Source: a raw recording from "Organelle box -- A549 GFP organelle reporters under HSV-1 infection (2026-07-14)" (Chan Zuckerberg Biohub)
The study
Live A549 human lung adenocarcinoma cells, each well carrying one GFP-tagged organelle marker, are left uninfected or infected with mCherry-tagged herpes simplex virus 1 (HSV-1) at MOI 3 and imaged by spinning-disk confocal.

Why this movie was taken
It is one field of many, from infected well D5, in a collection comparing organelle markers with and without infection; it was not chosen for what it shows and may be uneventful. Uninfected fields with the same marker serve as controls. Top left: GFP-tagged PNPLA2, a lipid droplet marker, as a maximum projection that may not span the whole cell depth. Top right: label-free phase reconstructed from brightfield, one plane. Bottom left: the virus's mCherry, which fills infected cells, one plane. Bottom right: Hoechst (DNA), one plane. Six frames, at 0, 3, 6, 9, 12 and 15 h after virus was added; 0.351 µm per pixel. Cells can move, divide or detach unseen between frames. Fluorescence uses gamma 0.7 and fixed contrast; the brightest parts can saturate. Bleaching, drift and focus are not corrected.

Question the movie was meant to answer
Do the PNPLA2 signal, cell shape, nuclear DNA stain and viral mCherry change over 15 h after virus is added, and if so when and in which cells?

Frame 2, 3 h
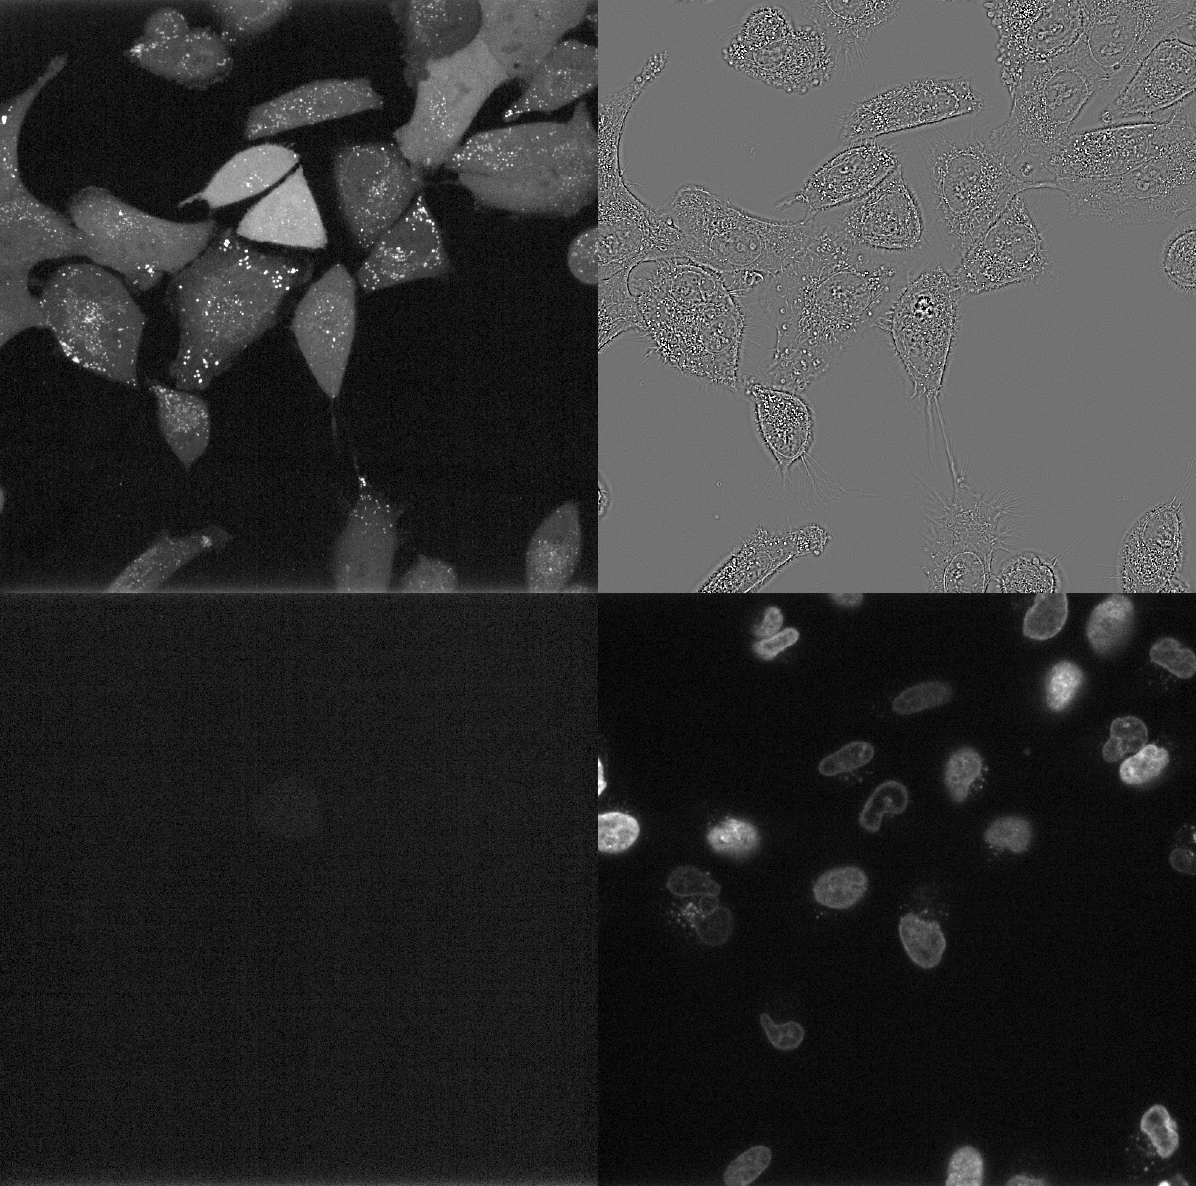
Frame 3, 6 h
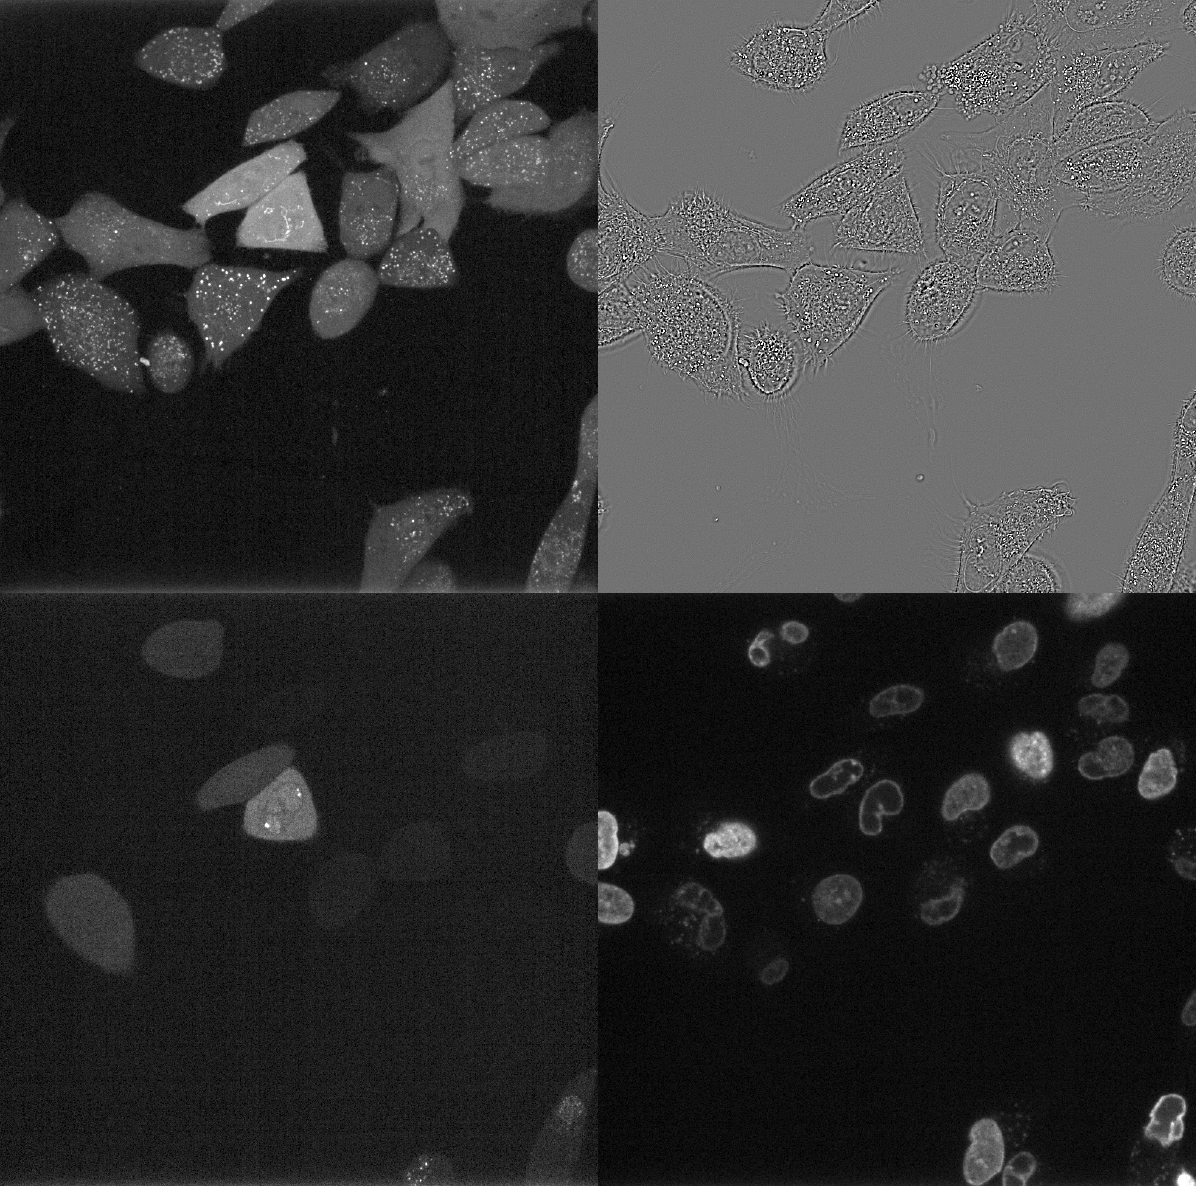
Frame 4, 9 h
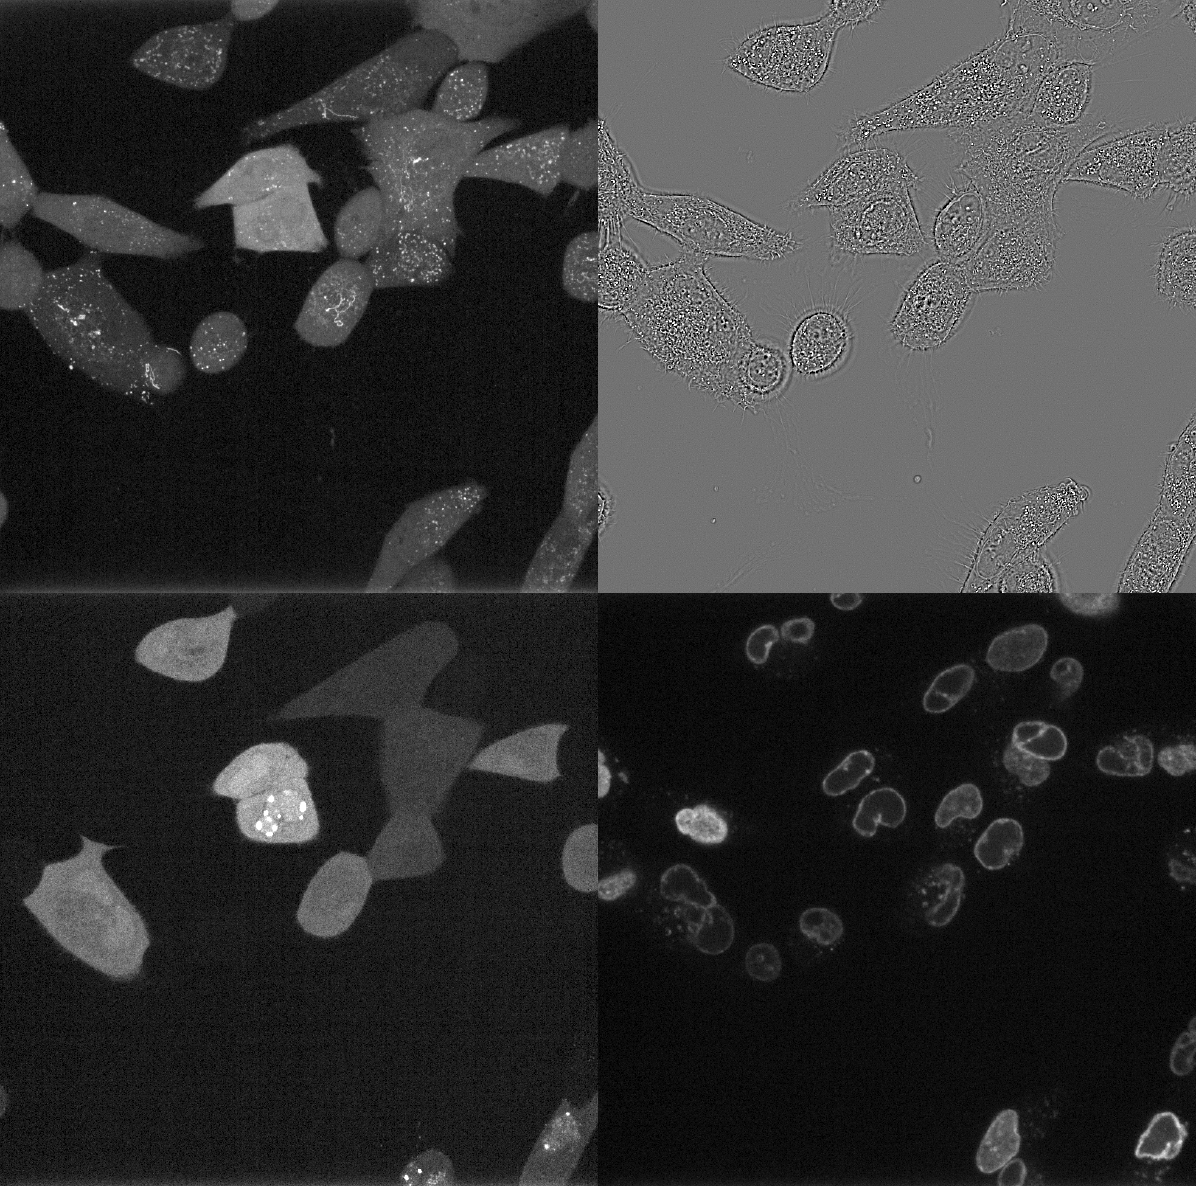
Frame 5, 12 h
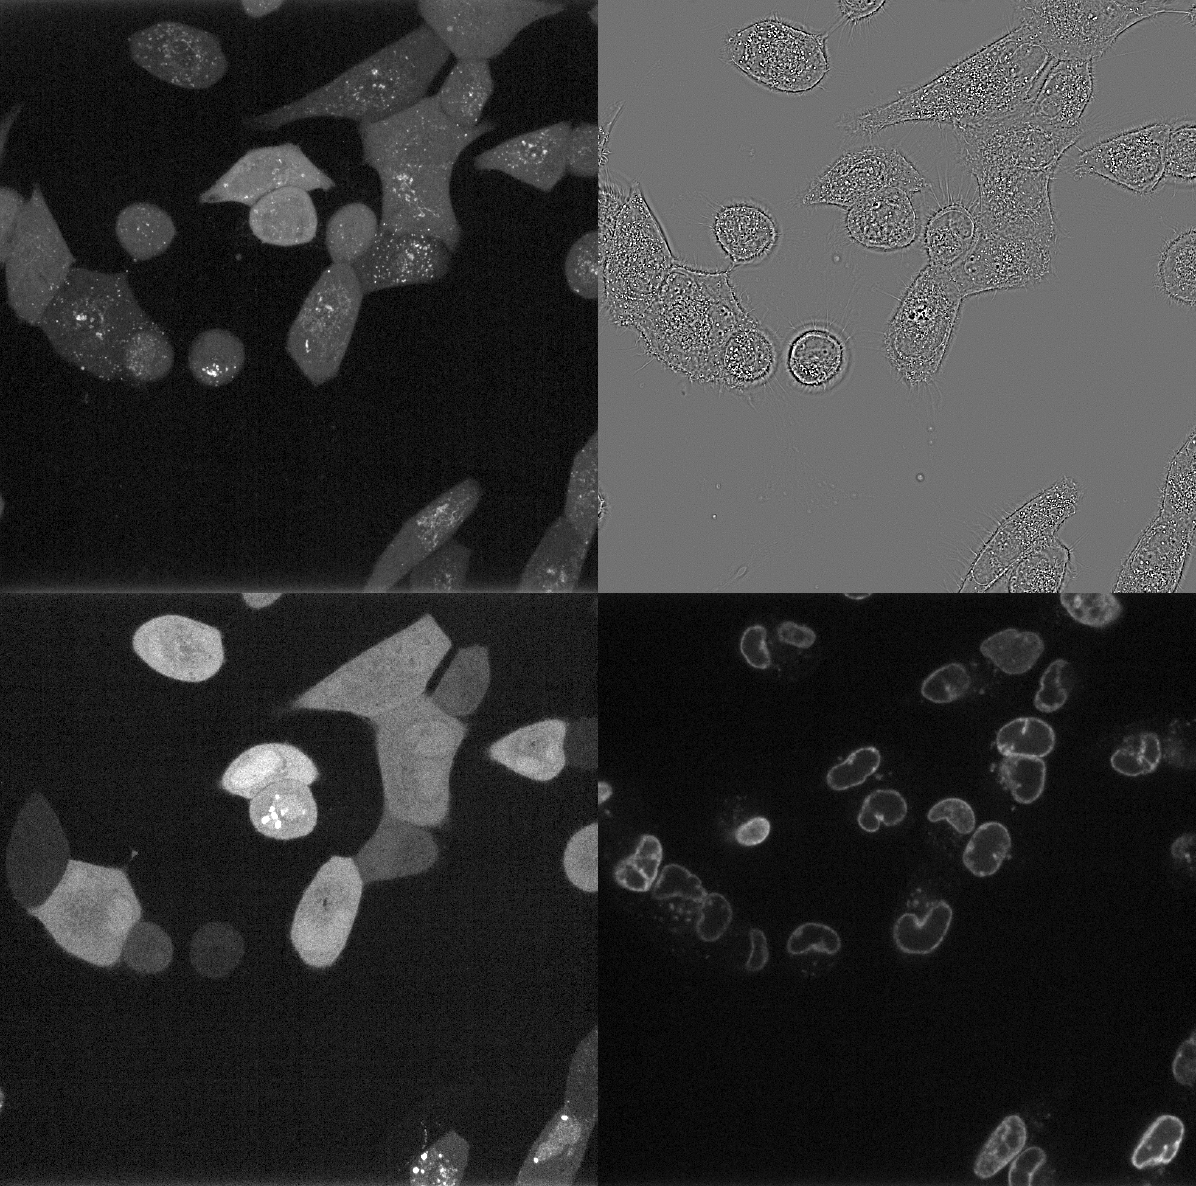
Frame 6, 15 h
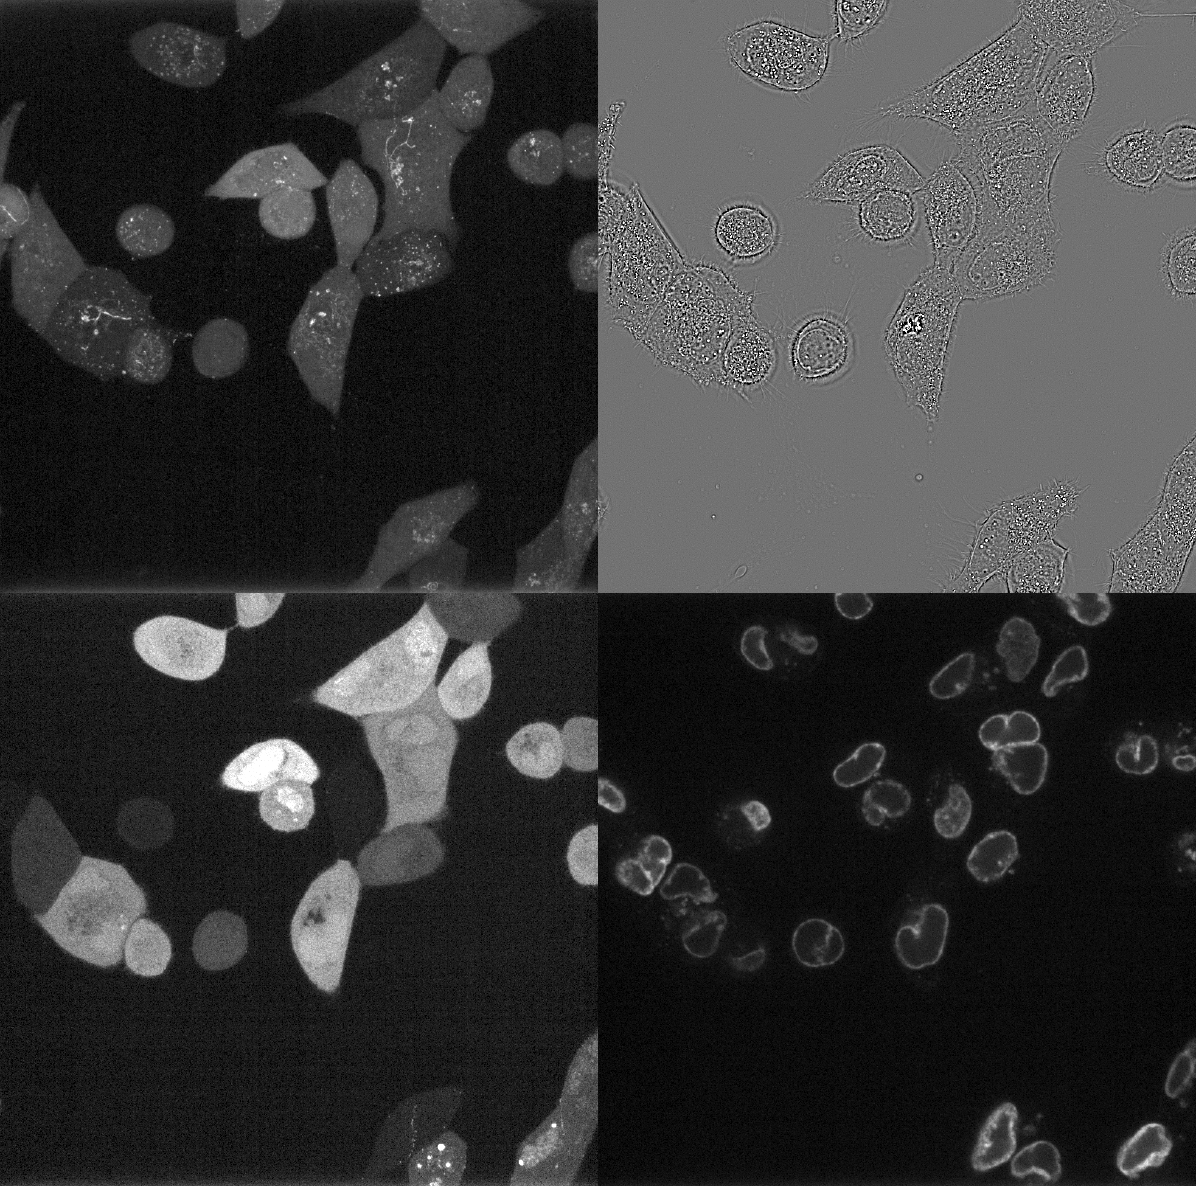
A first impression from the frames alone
PNPLA2 reorganises from puncta into long curled threads. Frames: threads curl through the former spindle cell at 9 h and lengthen in the spread and large cells by 15 h, reaching about 27 µm. Earlier notes found threads in two other infected fields and none in two uninfected ones. Known: PNPLA2 is expected on round droplets and in cytosol. Inference: aligned droplets, remodelled membrane, or filamentous assembly of the tagged enzyme.

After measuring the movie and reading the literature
Fat-droplet enzyme forms brief threads in HSV-1-infected cells
In four herpes-infected fields, about 15 cells briefly carried a fat-droplet enzyme on long, often branched threads between 6 and 15 hours, while two uninfected fields showed none; what the threads are made of is untested.

PNPLA2 (ATGL), which starts breakdown of stored fat, is normally seen as dots on droplets above a cytosolic haze. What is untested comes first: no second organelle marker was imaged, so thread identity is unknown; causation by the virus is inferred from two wells against two; and my test of nuclear proximity came out against it (median within-cell rank 0.47).

What is seen is robust within those limits. In shuffled crops, threads were called in 21 of 59 from infected fields at 6 h or later, 0 of 32 from infected fields at 0-3 h and 0 of 48 from uninfected fields. They belong to about 15 cells, plus one doubtful crop, in fields holding about 124 nuclei at 12 h; the two uninfected fields held about 68 and gave none. All four infected fields show threads. I had seen the fields before scoring. To check that dense droplets did not hide threads in controls, I pasted real ones in: 57 of 60 were detected, and I recognised 14 of 16, with none among 98 real candidates, five of them uncertain.

Threads appear as viral mCherry rises, from 6 h rather than 9 h. They are brief: 11 of 13 cells with a later frame had no clear thread 3 h on, often blobs instead; two kept theirs and the large D5_10 cell had one again at 15 h (unblinded). So steady lengthening is not supported, nor is a change 'from puncta into threads': puncta persist and their density falls in uninfected cells too. The 27 um length was not reproduced; my largest object was 21.9 um.

Inference: branches, rings and short life suggest membrane tubules. ATGL traffics through ER exit site and ERGIC membranes and is regulated at the Golgi. The nearest opened paper, PMC9262197, reports GM130 Golgi tubular early and fragmented late in HSV-1 infection. I favour remodelled early-secretory or Golgi membrane at about 50%, lowered because nuclear proximity failed. Enzyme filaments, endosomal tubules and ER folds stay open.

Projection may exaggerate branching and nuclear overlap, and size reduction could smooth close dots, but uninfected fields had identical processing. What remains new is ATGL on brief threads in infected live cells; the record reports no result and my searches found no such report. Organelle and lipid co-imaging, native ATGL staining and blind scoring of all 50 fields are the needed tests.

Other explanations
Filamentous self-assembly of the tagged enzyme, about 15%. For: few, bright, smooth threads, no nuclear preference. Against: branches and rings suit membrane better, but bundles cannot be excluded.
Recycling-endosome tubules, about 14%. For: long CD71 tubules occur in HSV-1-infected cells depleted of CHMP4C (PMC8262985). Against: depletion was needed, and nothing read places ATGL there.
ER or nuclear-envelope folds, about 10%. For: controls show a faint perinuclear rim (crops 115, 138). Against: some threads lie off the nucleus (1.5-6.6 um median distance in 6 of 21).
Chance rows of droplets in the projection, about 3%: 0/98 real uninfected candidates against 14/16 pasted threads.
External fibres or debris, about 3%: present in C5_7 and C5_1; may explain the doubtful crop, not the branched threads inside cells.
Mitochondria, under 2%: elongated and branched in HSV-1 but should be far more numerous.
Rounding, stress or tag level rather than virus, about 3%: few rounded control cells, no mock-stressed well; tag expression relative to native enzyme is not stated in the record.

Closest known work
NEAREST: PMC9262197 (opened): HSV-1 in HFF and U2OS cells; lipid droplets transiently larger, mitochondria longer and branched, GM130 Golgi clustered and tubular early, fragmented late. Same: virus, MOI 3 for the Golgi work, tubular-then-fragmented order. Differs: other cells, fixed or cryo, and no ATGL in the passages read. Left as new: ATGL on threads, and their brief lifetime in live cells.
PMC3138737 (opened): ATGL binds GBF1; blocked ATGL collects at ER exit sites; route includes ERGIC-53. Uninfected; no threads in the passages read.
PMC11021197 (opened): ATGL stability regulated at the Golgi by PtdIns4P. Glucose, not infection; no tubules in the passages read.
PMC8262985 (opened): CD71 tubules in HSV-1-infected, CHMP4C-depleted cells.
Abstract only: PMC7948757 (HSV-1 timestamp survey), PMC8280141 (early droplet induction), PMC2586367 (COPI and lipases).
No paper found describes ATGL/PNPLA2 on threads during herpesvirus infection.

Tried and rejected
Juxtanuclear location: tested and not supported, so removed as evidence; nuclei were segmented from one plane and the threads are projected, so the test is weak in both directions. Hessian ridge detector: unspecific, dominated by borders and clustered puncta. Line-opening detector: raw counts as high in uninfected as in infected fields, so the claim rests on shuffled visual scoring with a pasted-thread control. Droplets turning into threads: rejected, puncta decline in controls too. Steady lengthening: rejected. Bleed-through: not seen for threads; some late blobs overlap cytoplasmic Hoechst signal and were not pursued.
Could processing have made it? Projection can superimpose separate objects, so branching and nuclear overlap may be partly apparent; size reduction and gamma raise faint detail and can smooth close puncta; bright pixels saturate at 255. Uninfected fields had the same processing and gave none. Three-hour sampling hides true lifetimes.

